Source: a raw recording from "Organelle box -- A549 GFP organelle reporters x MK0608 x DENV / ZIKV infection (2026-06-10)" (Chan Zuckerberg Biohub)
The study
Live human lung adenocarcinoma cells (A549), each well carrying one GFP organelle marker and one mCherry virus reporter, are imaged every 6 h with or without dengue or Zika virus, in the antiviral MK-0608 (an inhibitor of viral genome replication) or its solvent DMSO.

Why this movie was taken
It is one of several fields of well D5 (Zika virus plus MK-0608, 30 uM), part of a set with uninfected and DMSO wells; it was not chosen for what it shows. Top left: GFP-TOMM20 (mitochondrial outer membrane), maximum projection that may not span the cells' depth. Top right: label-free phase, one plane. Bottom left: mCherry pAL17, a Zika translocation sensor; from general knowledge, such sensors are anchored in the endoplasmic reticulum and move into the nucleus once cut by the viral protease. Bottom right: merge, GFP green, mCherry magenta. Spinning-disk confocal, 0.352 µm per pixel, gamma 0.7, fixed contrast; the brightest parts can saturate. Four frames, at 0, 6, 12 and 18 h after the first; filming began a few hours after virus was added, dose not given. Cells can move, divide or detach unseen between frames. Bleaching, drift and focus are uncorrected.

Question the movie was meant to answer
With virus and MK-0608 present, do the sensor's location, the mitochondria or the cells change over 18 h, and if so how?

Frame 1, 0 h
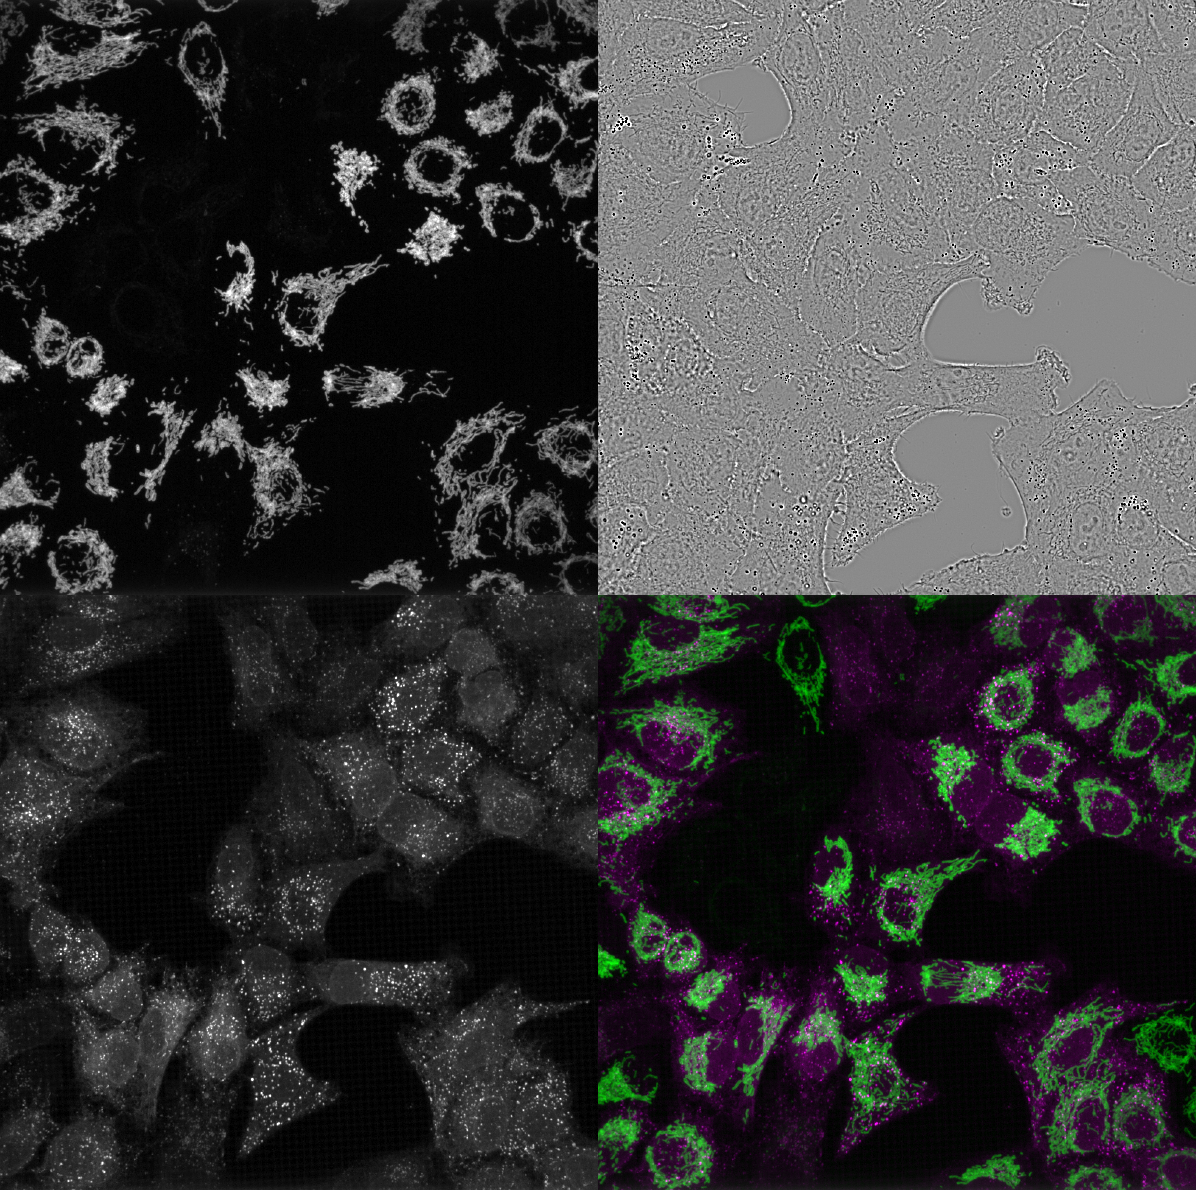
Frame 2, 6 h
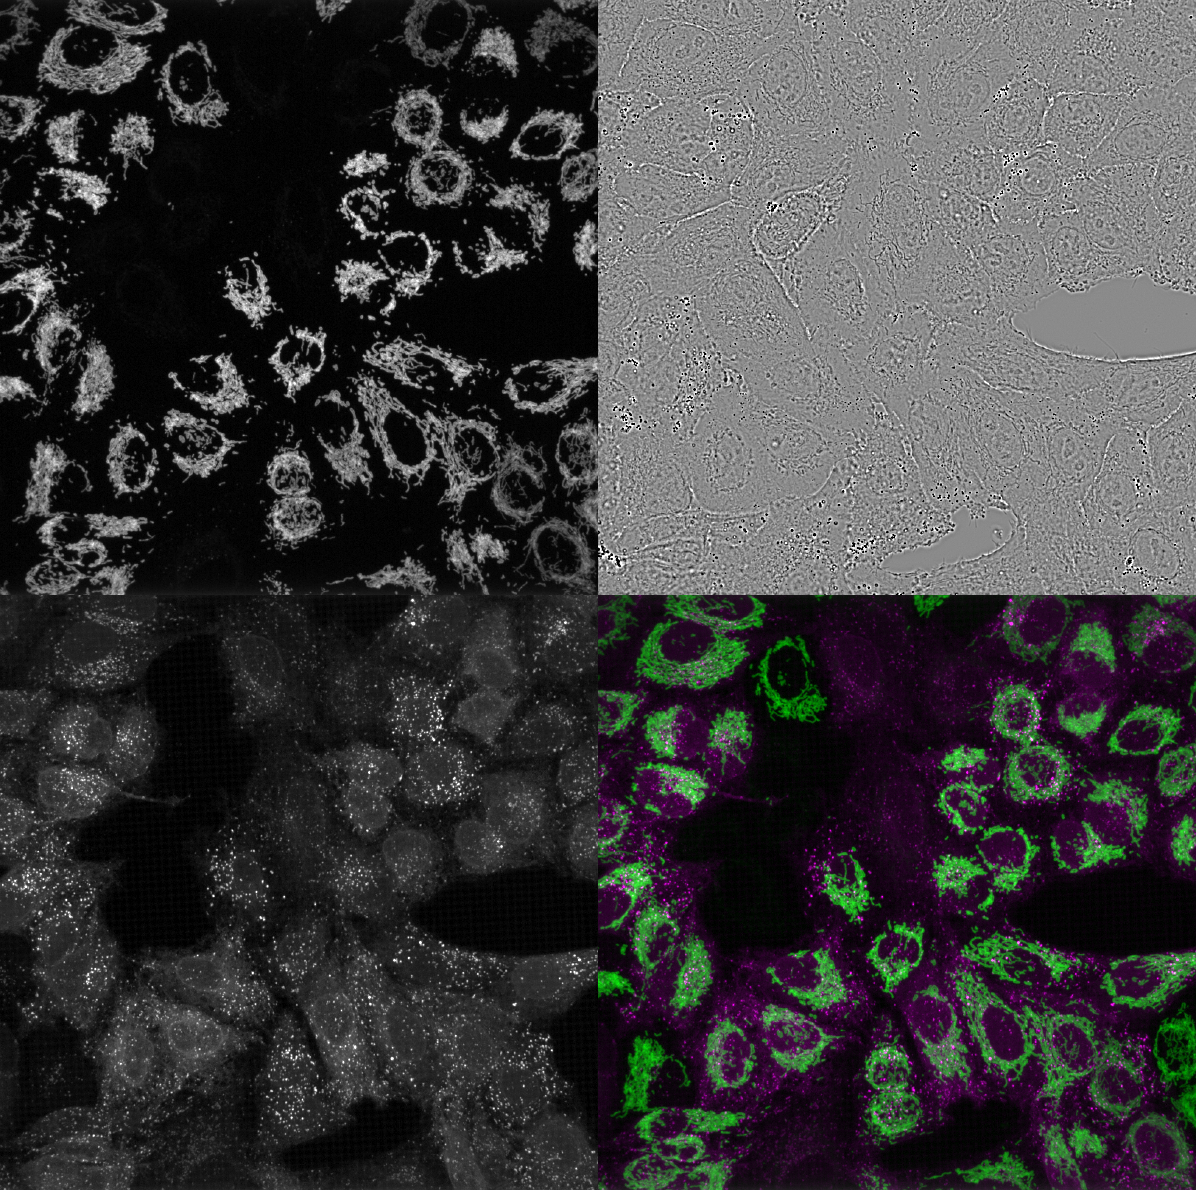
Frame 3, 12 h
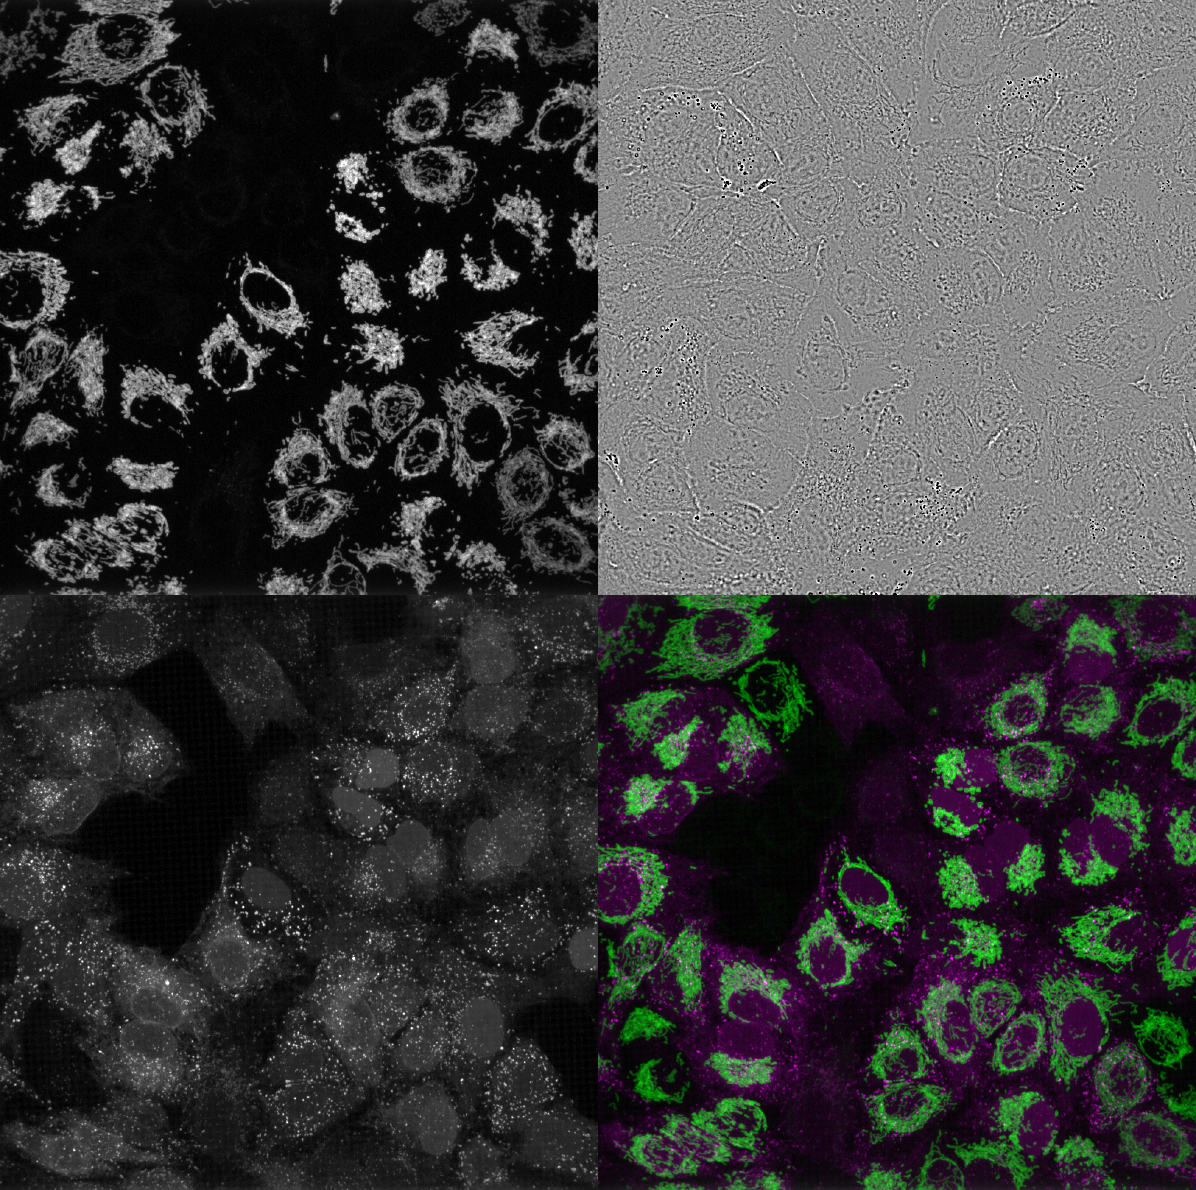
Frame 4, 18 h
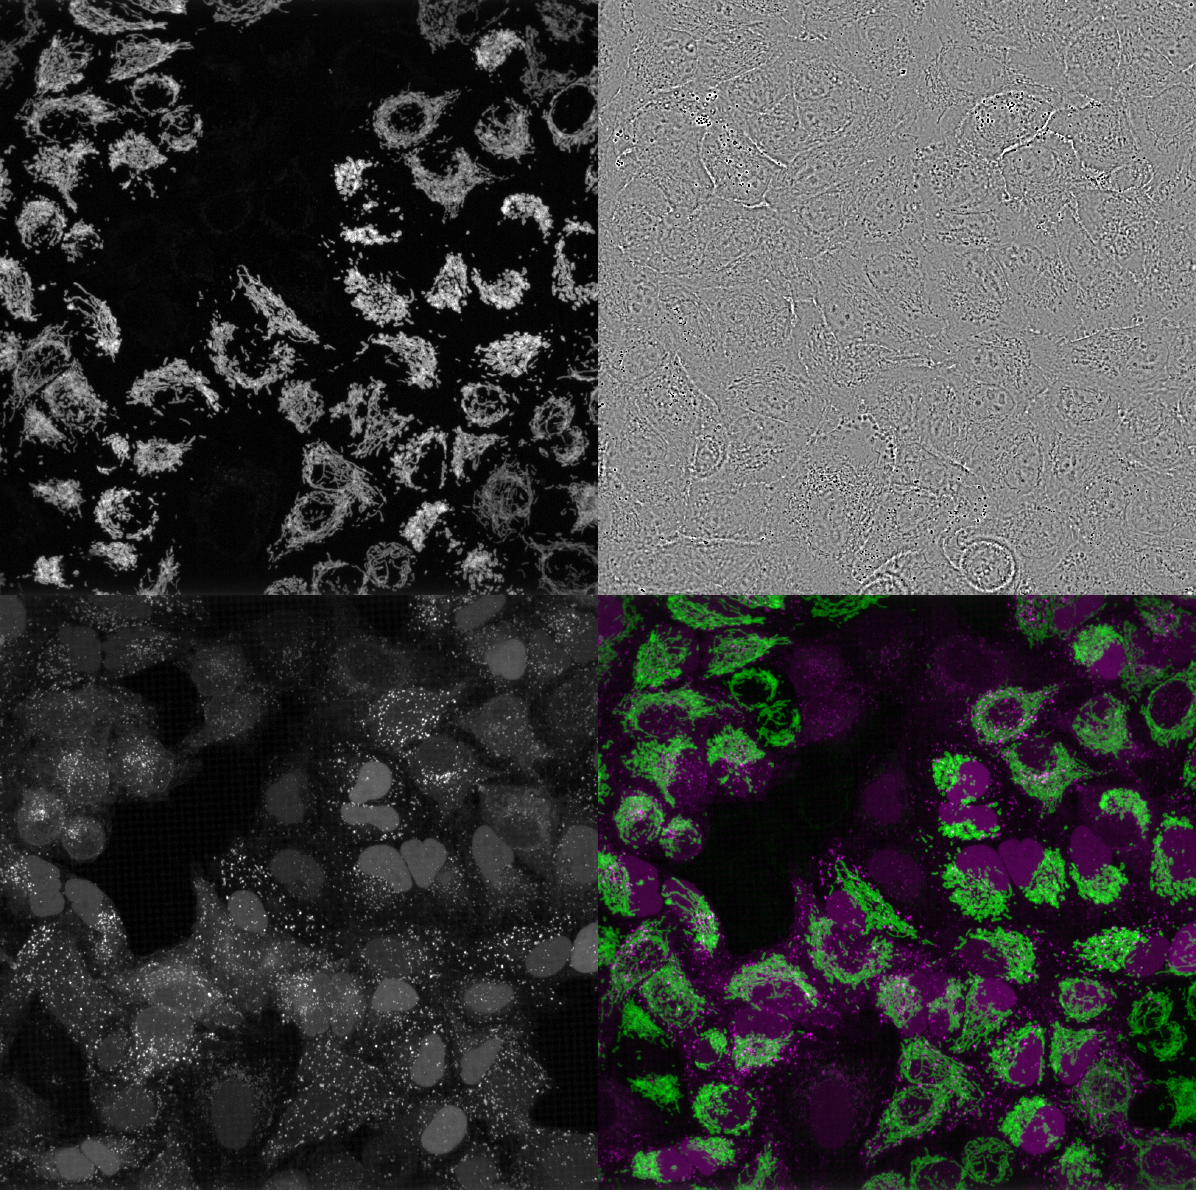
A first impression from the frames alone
Delayed, spreading nuclear release of the Zika protease sensor despite 30 uM MK-0608. No nucleus is clearly filled at 0 or 6 h. A subset fills at 12 h, and about 20 are filled at 18 h, with three matched nuclei brightening further (earlier notes). Cytoplasmic haze drains around the brightest nuclei, as expected if ER-anchored sensor is cut and imported. Comparison fields in the notes show almost no filling without virus and filling about 6 h earlier in DMSO. A nucleoside polymerase inhibitor should not stop translation of incoming genomes, so slow accumulation of cut sensor is one explanation. Incomplete block of replication, drug depletion or slow drug activation in A549 cells are others. Recruitment of new cells late in the movie favours continuing protease production but does not prove it, because slow accumulation could cross a visibility threshold at different times.

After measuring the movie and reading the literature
Antiviral well: Zika sensor fires late, not never
In two fields of one well given Zika virus and the replication blocker MK-0608, a red sensor filled 30 detected nuclei by 18 h, later and less often than in two fields of one infected well without drug, while two uninfected fields had only one doubtful detection each.

What could not be tested comes first. These movies contain no measure of viral RNA or protease, no protease inhibitor or uncleavable sensor, and one well per condition. Cause and mechanism below are therefore inference.

Zika virus cuts its own polyprotein with a protease. The sensor, from general knowledge, is tethered to the endoplasmic reticulum and enters the nucleus once cut. MK-0608 targets a later step than first translation: copying of the genome. Does the sensor still fire with the drug present?

It does, late. In two fields of the drug-treated infected well, 0, 0, 6 and 30 filled nuclei were detected at 0, 6, 12 and 18 h. Two infected DMSO fields gave 0, 11, 54 and 60; two uninfected fields, one with drug, gave 0, 0, 0 and 2, both vanishing at stricter cut-offs. The order survives division by mitochondria-covered area, a stand-in for cell number. Three nuclei followed by hand in the main field are unchanged or unfilled at 6 h and roughly double by 18 h, for example 95, 95, 167, 248. Saturation is negligible. Uninfected fields had the same processing, so projection is unlikely to have made the signal.

Some measurements went against the first reading. Correctly matched filled nuclei brighten from 12 to 18 h, but their bright area shrinks, and intensity times area rises in only 3 of 6 and 1 of 4. Concentration rises; total sensor may not. Haze beside matched nuclei in the main field fell in 4 of 7 only. 'Spreading' across the sheet rests on one weak test in one field.

The likeliest account is that the drug slows replication without stopping it, so protease arrives later and in fewer cells. Protease made from incoming genomes alone is a real rival: it should start early, and strict counts at 6 h are zero, but a visibility threshold with four frames cannot dismiss it. A lower virus dose in the drug well is another; dose and time of drug addition are not recorded.

The nearest paper (PMC5850402) shows the same kind of sensor filling A549 nuclei from 8 to 9.5 h after Zika infection, without drug in the passages read. MK-0608 inhibits Zika in Vero, nearly abolishing antigen at 11 uM, and a relative inhibits a dengue sensor assay. What is left as new is small: late filling in one well at 30 uM, in an expected combination. Its use is a caution that this drug arm is delayed, not free of sensor activation by 18 h.

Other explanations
1) Protease made from incoming genomes only, with slow accumulation of cut sensor: about 20%. For: a polymerase inhibitor should not stop first translation; total nuclear signal need not be rising after 12 h. Against: input translation is early by general knowledge, yet strict counts at 6 h are 0 in 2 of 2 drug fields and 3 tracked nuclei rise only later. A threshold and four frames cannot exclude it. 2) Well difference in virus dose, cell density or state between D5 and C5, not drug: about 12%. The area-normalised counts lessen density, but dose is unknown and each condition is one well. 3) Late drug addition, slow activation or depletion: about 10%; overlaps with incomplete block, and the record does not say when drug was added. 4) Nuclear leak, drug toxicity or division without virus: about 2%; uninfected MK-0608 shows 0/0/0/1. Compaction of nuclei may explain part of the brightening of already filled nuclei, not the change from below haze to several times above it. 5) Focus, bleaching or display: about 1%.

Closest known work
Nearest: PMC5850402 (opened): A549 cells with an ER-anchored Zika protease sensor; nuclear filling first at 8-9.5 h at MOI 10, fraction rising over 28 h, none in mock, with uncleavable and protease-dead controls. Same cell line and principle; passages read show no antiviral test, only drug screening as a proposal. Left as new: the late filling under MK-0608 in one well. PMC4862633 (opened): MK-0608 (7DMA) against Zika in Vero; antigen almost blocked at 11 uM, RNA yield down 1.7 log10 at 22 uM and 3.9 at 45 uM or more; viral RNA synthesis starts at 10-12 h; no live sensor, not A549. PMC5697845 (opened): protease-driven dengue sensor assay inhibited by 2'-C-methyladenosine, a close relative; bulk endpoint, no delay. PMC9640912 (opened): dengue sensor enters nuclei from about 8 h in U2OS; no antiviral in the passages read. PMC12928577 (opened): MK-0608 active against dengue in A549, IMR90, HepG2 and Huh7.5 at a fixed 24 h endpoint; discusses cell-type-dependent activation.

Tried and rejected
First detector counted 22-59 objects in every field, uninfected included; dropped. Acceleration of total nuclear sensor: tested by intensity x area and not supported. Spatial spread: weak null, not used. Cytoplasmic draining: weak in the main field, clear in DMSO. One automatic match was wrong and removed. Could projection or excerpting make this? The mCherry projection is not stated; overlying cytoplasm would hide a filled nucleus rather than make one, and uninfected fields processed alike lack filling. Fields are excerpts of one well each, and only 2 of 16 fields per infected condition were measured, so field choice may change the size of the delay. Six-hour sampling sets its precision. One search was refused, limit reached.

